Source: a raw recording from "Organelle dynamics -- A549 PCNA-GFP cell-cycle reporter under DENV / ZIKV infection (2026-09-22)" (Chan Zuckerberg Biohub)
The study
Live A549 human lung adenocarcinoma cells, with PCNA endogenously tagged with GFP as a cell-cycle (S-phase replication-focus) reporter, were left uninfected or infected with dengue or Zika virus at MOI 5 and imaged in 3D on a correlative label-free and light-sheet microscope. 70,000 cells were seeded per well. Each condition has 28 fields from a single well.

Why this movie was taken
It is one of the Zika fields (MOI 5, well C4), collected for comparison with uninfected (C2) and dengue (C3) wells; it was not chosen for what it shows. Left: PCNA-GFP fluorescence (white), an archive projection that may not span the full cell depth, shown with gamma 0.55; the brightest parts can saturate. Right: label-free phase of the same field, one plane. No channel reports which cells are infected. 91 frames, 30 min apart, from 3 h to 48 h after infection, so infection itself is not filmed; 0.227 µm per pixel; no printed clock or scale bar. No correction for bleaching, drift or focus was added. Fields of one well can overlap and are not independent replicates.

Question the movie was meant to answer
Over this period after Zika virus was added, what happens, if anything, to the PCNA signal and its pattern, and to the cells' division, shape and number?

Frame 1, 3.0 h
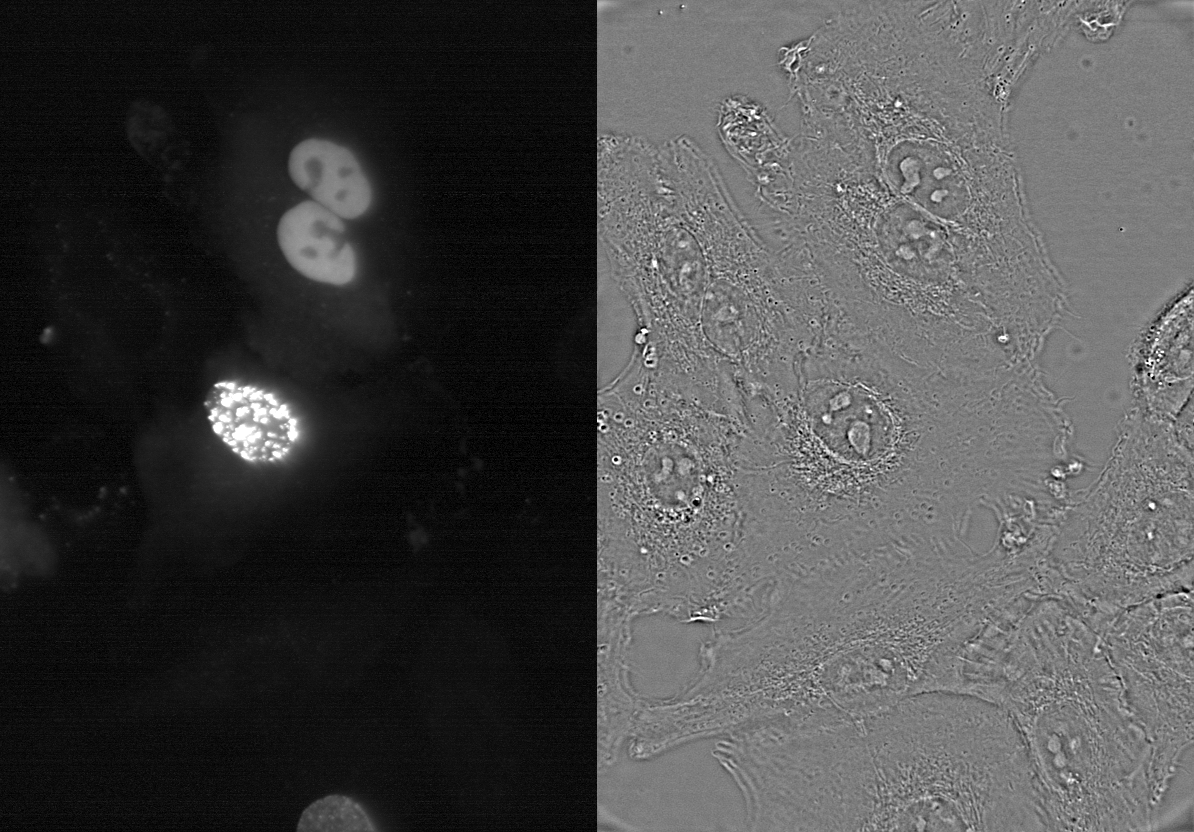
These are A549 lung epithelial cells, flat and spread, and the experiment asks whether Zika changes their DNA replication, division or survival. PCNA is the sliding clamp that holds DNA polymerases on the template. In G1 and G2 it is diffuse through the nucleoplasm. In S phase it gathers at replication sites, with many foci early, a fine, even pattern in mid S and fewer, larger clusters as heterochromatin is copied late. Zika copies its RNA on remodelled ER membranes in the cytoplasm, so any effect on PCNA would be indirect, through cell-cycle control, stress or death.

At 3 h the cells look healthy, with broad lamellae, granular perinuclear cytoplasm and distinct nucleoli. One central nucleus is replicating DNA, its PCNA packed into coarse, intense foci that suggest mid-to-late S phase, though saturation may enlarge them. Two abutting nuclei above it hold diffuse PCNA that spares the nucleoli, so they are outside S phase. Paired lines run between them and each has its own crescent of granules, so they are more likely two tightly apposed cells, perhaps sisters, than one binucleate cell. A nucleus at the field's lower edge holds fine PCNA points and is probably in S phase too. Phase shows about a dozen nuclei, most with little or no PCNA signal, which may mean low tagged-protein expression rather than a resting state. Nothing yet shows which cells are infected.

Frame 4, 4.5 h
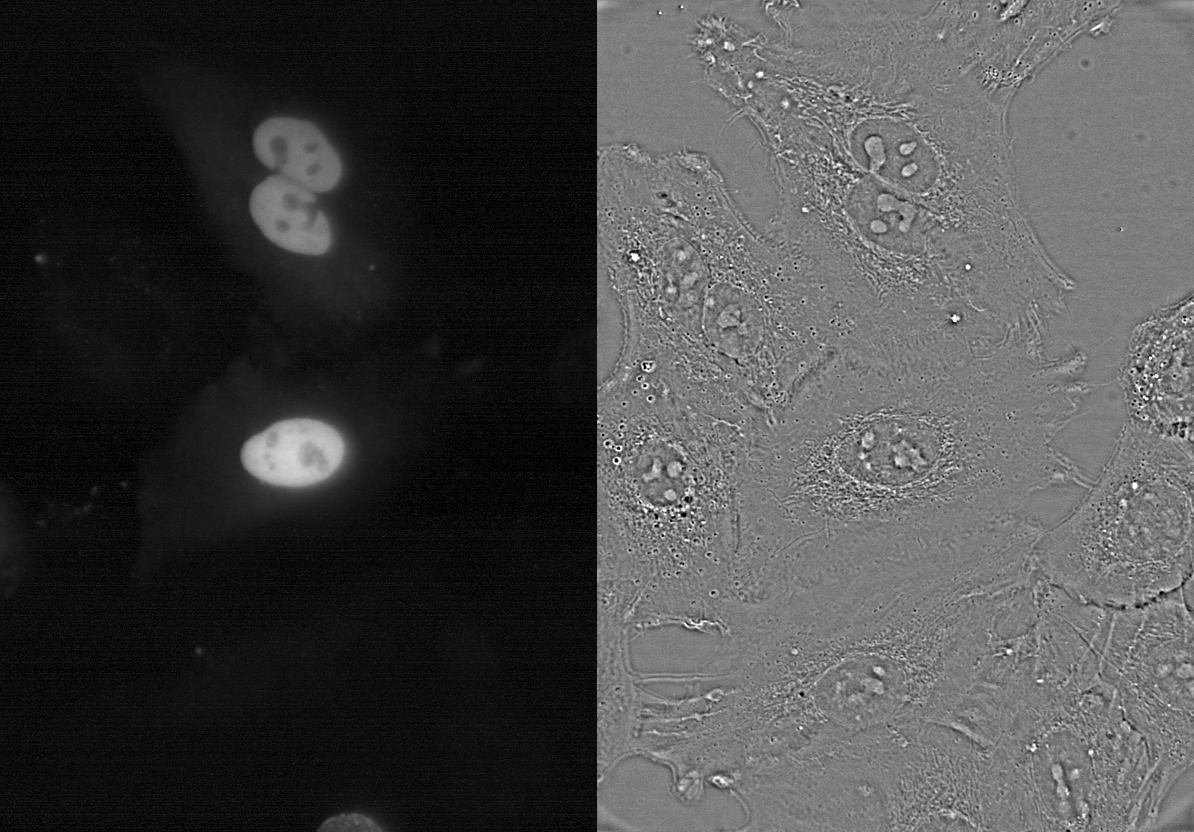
The central cell has finished DNA replication and entered G2. By 3.5 h its dense PCNA foci have given way to diffuse nucleoplasmic signal with only a few pinpoint foci; at most one or two remain at 4.0 h, and none are clear by 4.5 h. Clamps were probably unloaded as the last replication sites finished, which makes late S the better reading of the first frame. The nucleus stays bright, so PCNA was redistributed rather than obviously lost. Clearing within 30 min looks abrupt, but nuclei in the uninfected well lose their late clusters within an hour before dividing, so no stress need be invoked; entry into mitosis later would confirm normal G2.

The two upper nuclei move together but stay separated by a double line that grows clearer by 4.5 h, as expected for two neighbouring cells. Their PCNA stays diffuse. That pair has pushed a process into the cell-free gap beside it, and neighbours keep remodelling their lamellae. No cell visibly divides or dies, and nothing here can be assigned to Zika.

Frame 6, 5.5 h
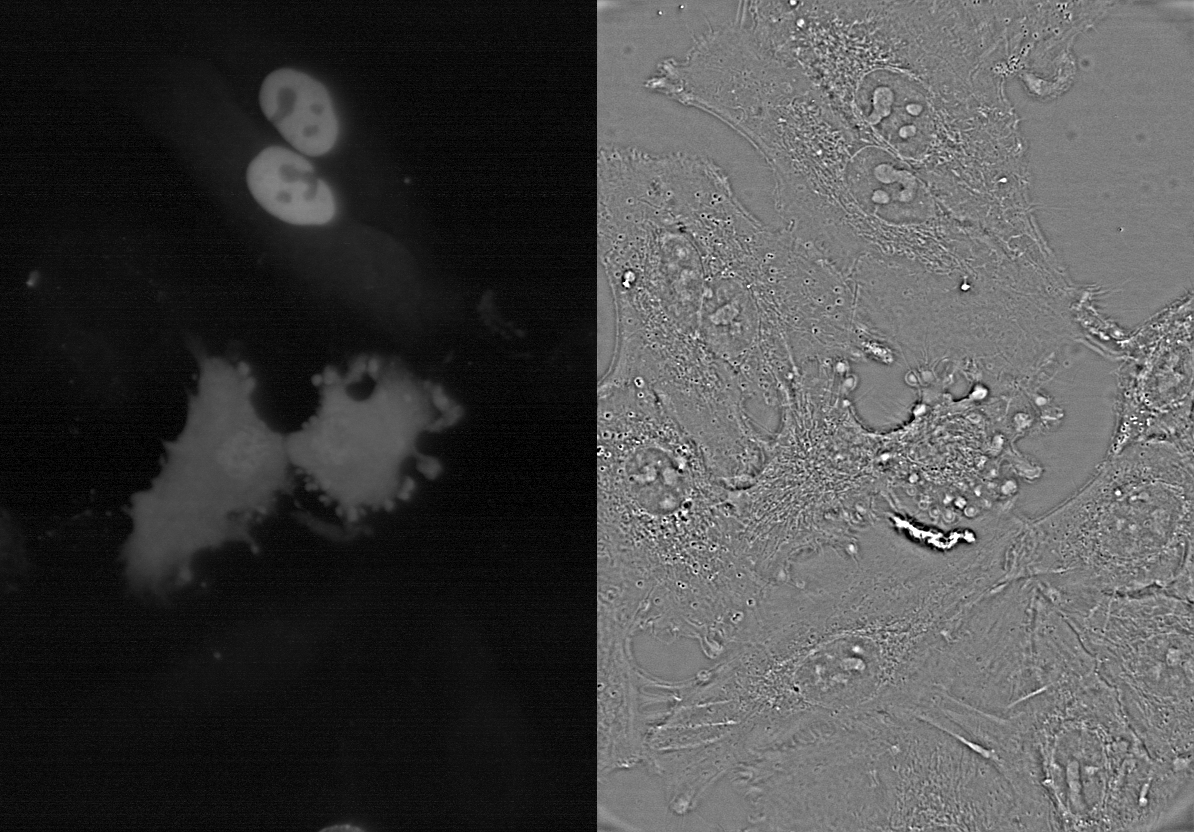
The central cell has divided, which supports the normal G2 reading over a stress-driven release of PCNA. By 5.0 h it has rounded up, leaving retraction fibres anchored to the substrate. The nuclear envelope has broken down, so PCNA fills the whole cell except for a dark bar, the metaphase plate seen edge-on, because condensed chromosomes hold little PCNA. The nuclear signal falls mainly because the protein is diluted into the cytoplasm, not necessarily because it is destroyed.

By 5.5 h two daughters are joined only by a narrow waist, in late cytokinesis, and already respreading. Their blebs fit mitotic exit, with cortical tension changing, better than apoptosis. PCNA is still mostly cytoplasmic, with a faint mottled nucleus in each daughter, so nuclear import has probably only begun. Mitosis shows no delay, though G2 lasted only about 1–2 h, a little shorter than the roughly 2.5–4 h of cells in the uninfected well.

The upper pair stays diffuse for PCNA, a border now visible beyond both nuclei, and its lamella advances into the vacated space. This timely division gives no sign of a Zika block, but infection of this cell is unknown.

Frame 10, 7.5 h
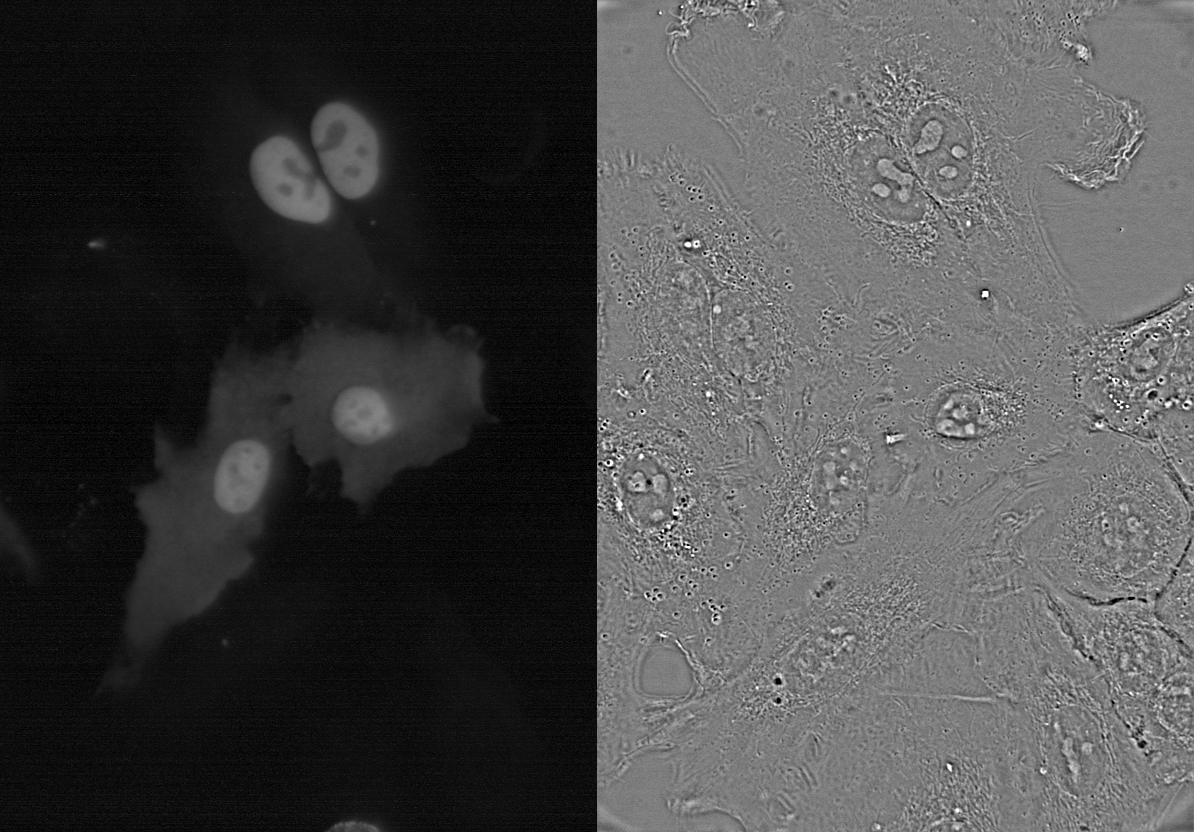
The daughters have left mitosis and entered early G1, rebuilding their nuclei and spreading again. Blebbing has stopped and both are flat by 6.0 h, confirming that it belonged to cytokinesis, not death. Their nuclear PCNA rises stepwise through 7.5 h while the cytoplasm dims, so the reformed envelopes are importing the dispersed protein; import is incomplete. The dark holes in the PCNA match nucleoli reassembling in phase, and no replication foci are present. A small refractile remnant between the sisters may be the midbody.

A second, PCNA-dim cell at the field's edge rounds up at 6.5 h and has flattened by 7.0 h; two neighbouring nuclei lie there at 7.5 h, so it probably divided too.

The paired PCNA-positive nuclei slide past each other along the border between their two cells, which now runs as a continuous line. Cell division evidently continues in this Zika-exposed well.

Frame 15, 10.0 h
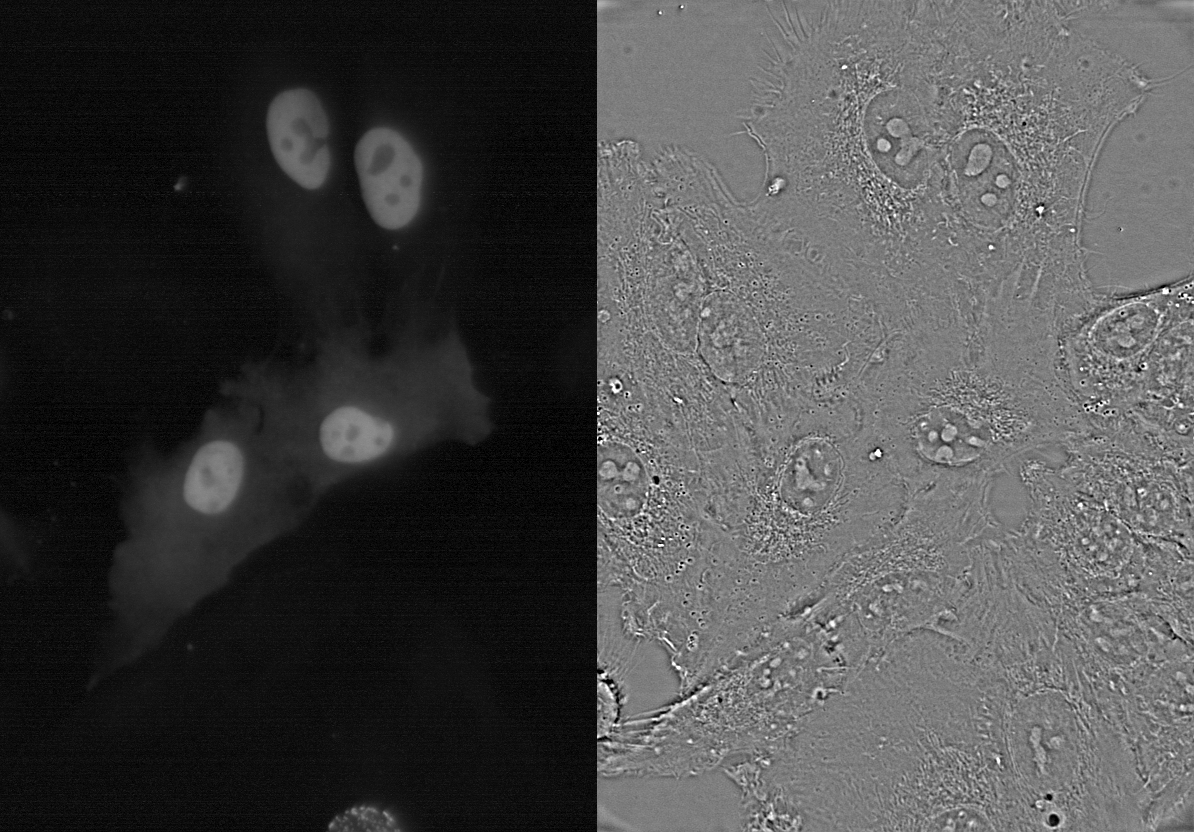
Cells keep dividing, and the dividers now include ones with very little PCNA signal, so faint signal here means low tagged-protein expression more often than a resting state. A flat, PCNA-dim cell below the G1 sisters at 8.0 h is two blebbing daughters joined by a thin bridge at 8.5 h, with faint PCNA through their cytoplasm. They respread by 9.0 h, and their nuclei have rebuilt nucleoli by 10.0 h. A neighbour to their right also rounds up at 8.5 h on retraction fibres and flattens; two nuclei lie there from 9.5 h, so it probably divided too.

The earlier sisters remain in G1, with enlarging nuclei, no foci and some PCNA still cytoplasmic. The lower-edge nucleus now shows clear bright PCNA foci that have coarsened since 8.5 h; its visible part held points at every earlier time too, so it has probably been replicating for at least 7 h and is nearing late S. The paired nuclei move apart, still diffuse. No cell visibly dies, and these rapid mitoses show no Zika block by 10 h, although infection remains unmarked.

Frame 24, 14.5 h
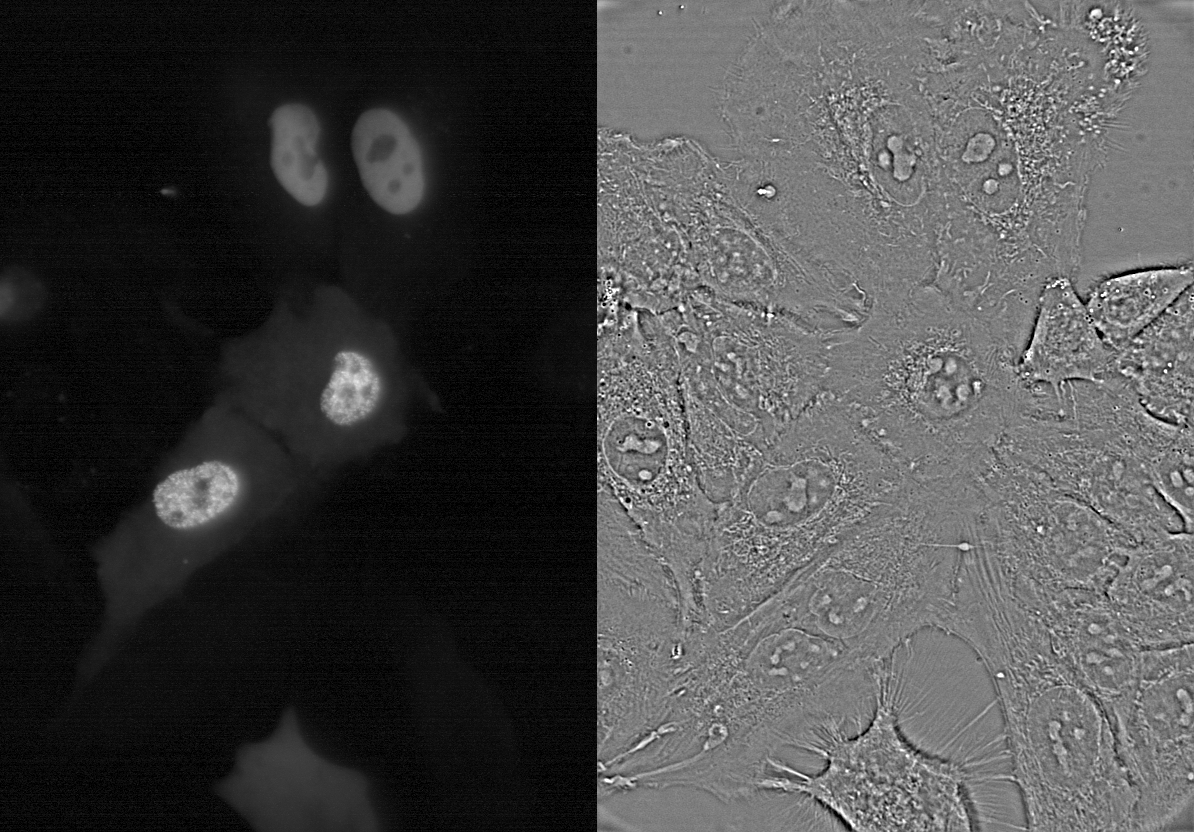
The sisters have left G1 and begun replicating DNA, loading PCNA onto chromatin as new foci. The upper one shows coarse, bright foci at 12.0 h, while the other is still diffuse; by 12.5 h both do, and dense foci persist through 14.5 h, fitting early-to-mid S. G1 therefore lasted about 6.5–7 h, with the sisters half an hour out of step. Their cytoplasmic PCNA also dims, consistent with continued nuclear import.

The lower-edge cell gathers its PCNA into large late-S clusters at 10.5 h, keeps only a few points at 11.0 h and is diffuse until 14.0 h. By 14.5 h it is retracting on fibres and PCNA fills the whole cell, as expected if its nuclear envelope has just broken down. A G2 of about 3–4 h then precedes probable mitotic entry.

Two adjoining PCNA-dim cells at the left divide in quick succession: one is in mitosis at 12.0 h and two cells respread there at 12.5 h, when its neighbour is rounded on retraction fibres with condensed chromosomes; that one blebs and flattens by 13.0–13.5 h. At the right edge, a PCNA-dim cell rounds at 14.0 h and two angular, respreading cells replace it, probably daughters. The upper pair stays diffuse, suggesting a prolonged G1, G2 or arrest. Others still cycle, so the well shows no general block.

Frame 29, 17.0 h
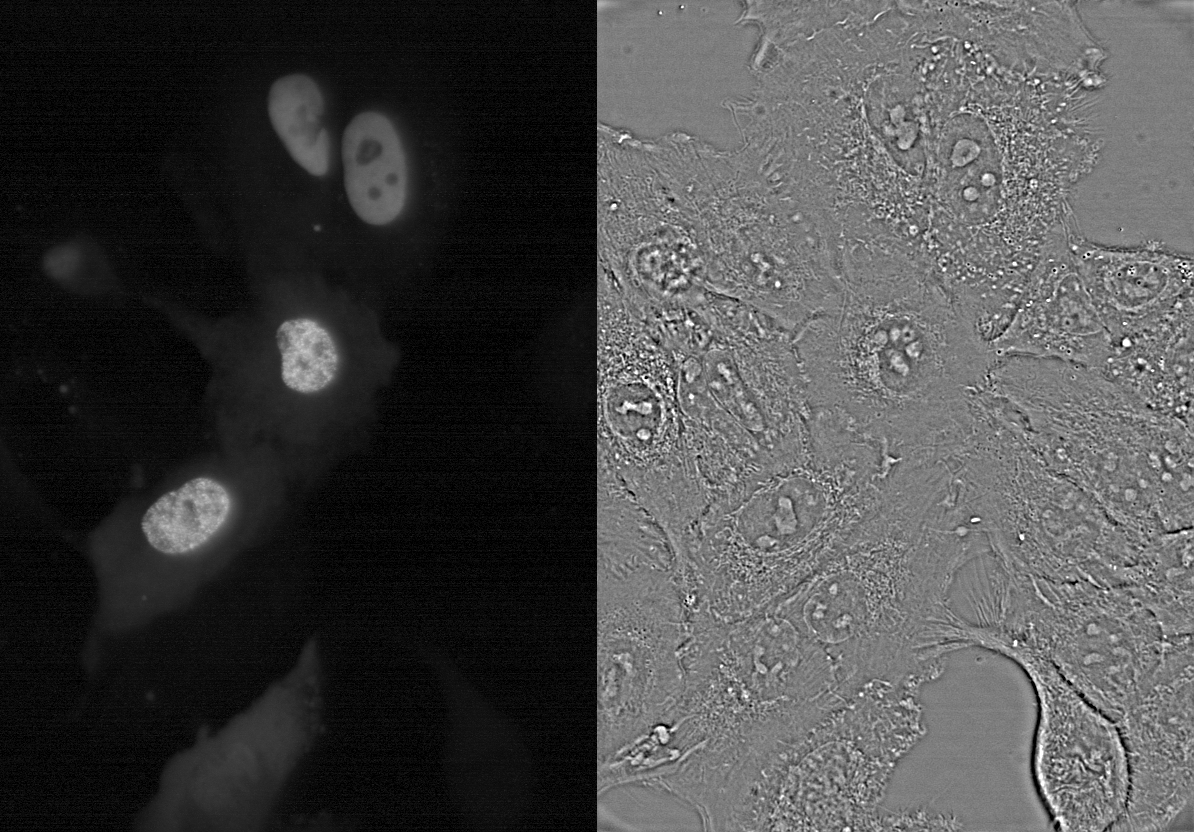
The lower-edge cell confirms its mitotic entry: it is a smooth sphere on retraction fibres at 15.0 h, blebs and elongates at 15.5 h, and respreads from 16.0 h, when a second blebbing margin appears beside it at the field edge, probably its sister. It has therefore left mitosis in about an hour. Its PCNA is still mostly cytoplasmic at 17.0 h, with only a hint of a nucleus, as nuclear import restarts.

Both G1-derived sisters keep replicating. Their PCNA foci become finer and more even, as expected when early S gives way to mid S, 4.5–5 h after they appeared.

The upper pair stays diffuse and its nuclei draw together again. In one of the two cells the granules, formerly clustered beside the nucleus, scatter outward from 15.5 h. These are probably vesicles being redistributed; stress or infection is possible but unproven. To the right of the gap, a PCNA-dim cell has contracted and thickened by 17.0 h, perhaps before mitosis. No cell visibly dies.

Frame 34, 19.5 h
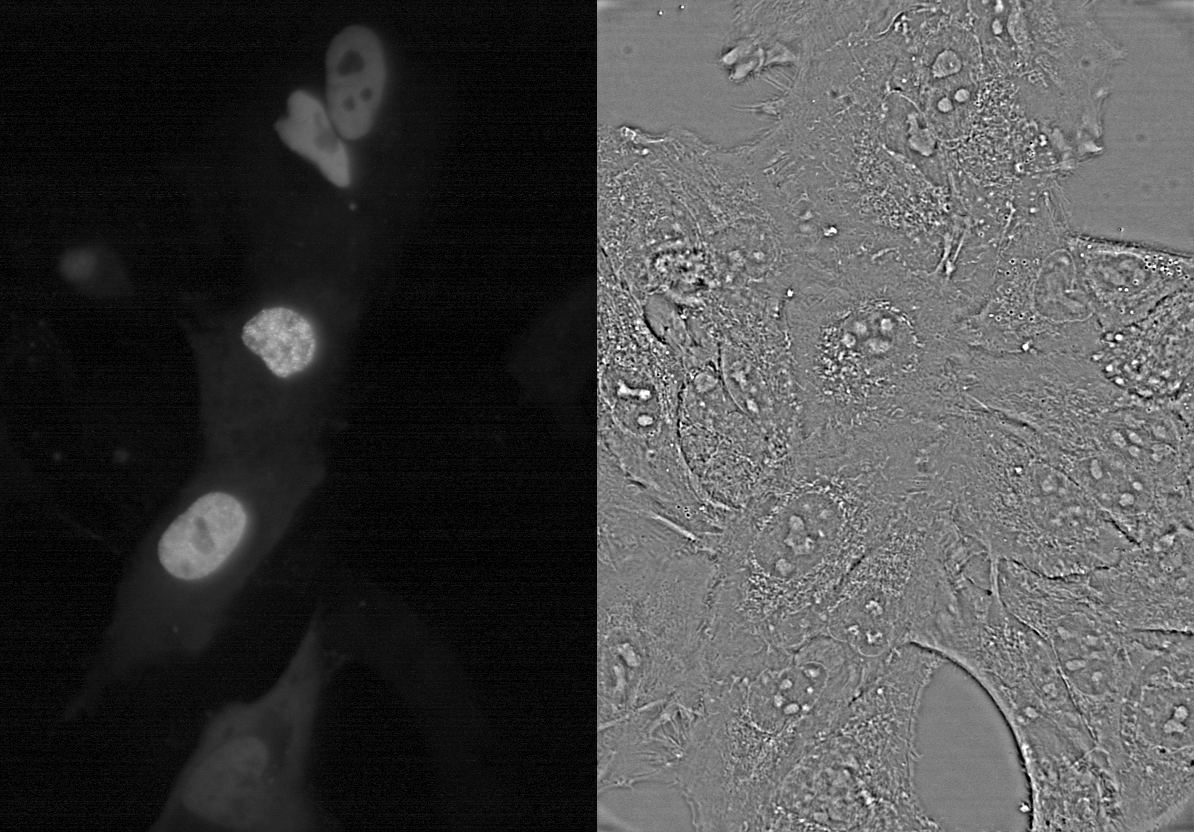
The sisters, born together, now diverge in S phase. Between 17.5 and 18.0 h the lower one loses its sharp PCNA foci, and by 19.0–19.5 h only faint mottling remains in a bright, still enlarging nucleus. Its foci lasted only about 6 h and never gathered into late-S clusters, whereas nuclei in the uninfected well keep foci for about 13–17.5 h and end with bright clusters. Its clamps have therefore probably come off before replication was complete, so entry into G2 is the less likely reading; finer, unresolved foci are possible. The upper sister still holds dense, patchy foci, as expected for mid S.

The lower-edge cell has re-formed its nucleus, faintly visible from 18.0 h, but much PCNA remains cytoplasmic as G1 import continues. The contracted cell beside the gap draws up further at 17.5 h and respreads along the gap by 18.0 h; division remains unproven.

The upper pair stays diffuse. Its nuclei slide past each other and one becomes notched, its outline indented, probably by cytoskeletal or neighbour pressure; indentation by perinuclear viral membranes is only a guess. A vesicle-rich cell stands out at the right edge from 18.5 h, perhaps stressed. No cell visibly dies.

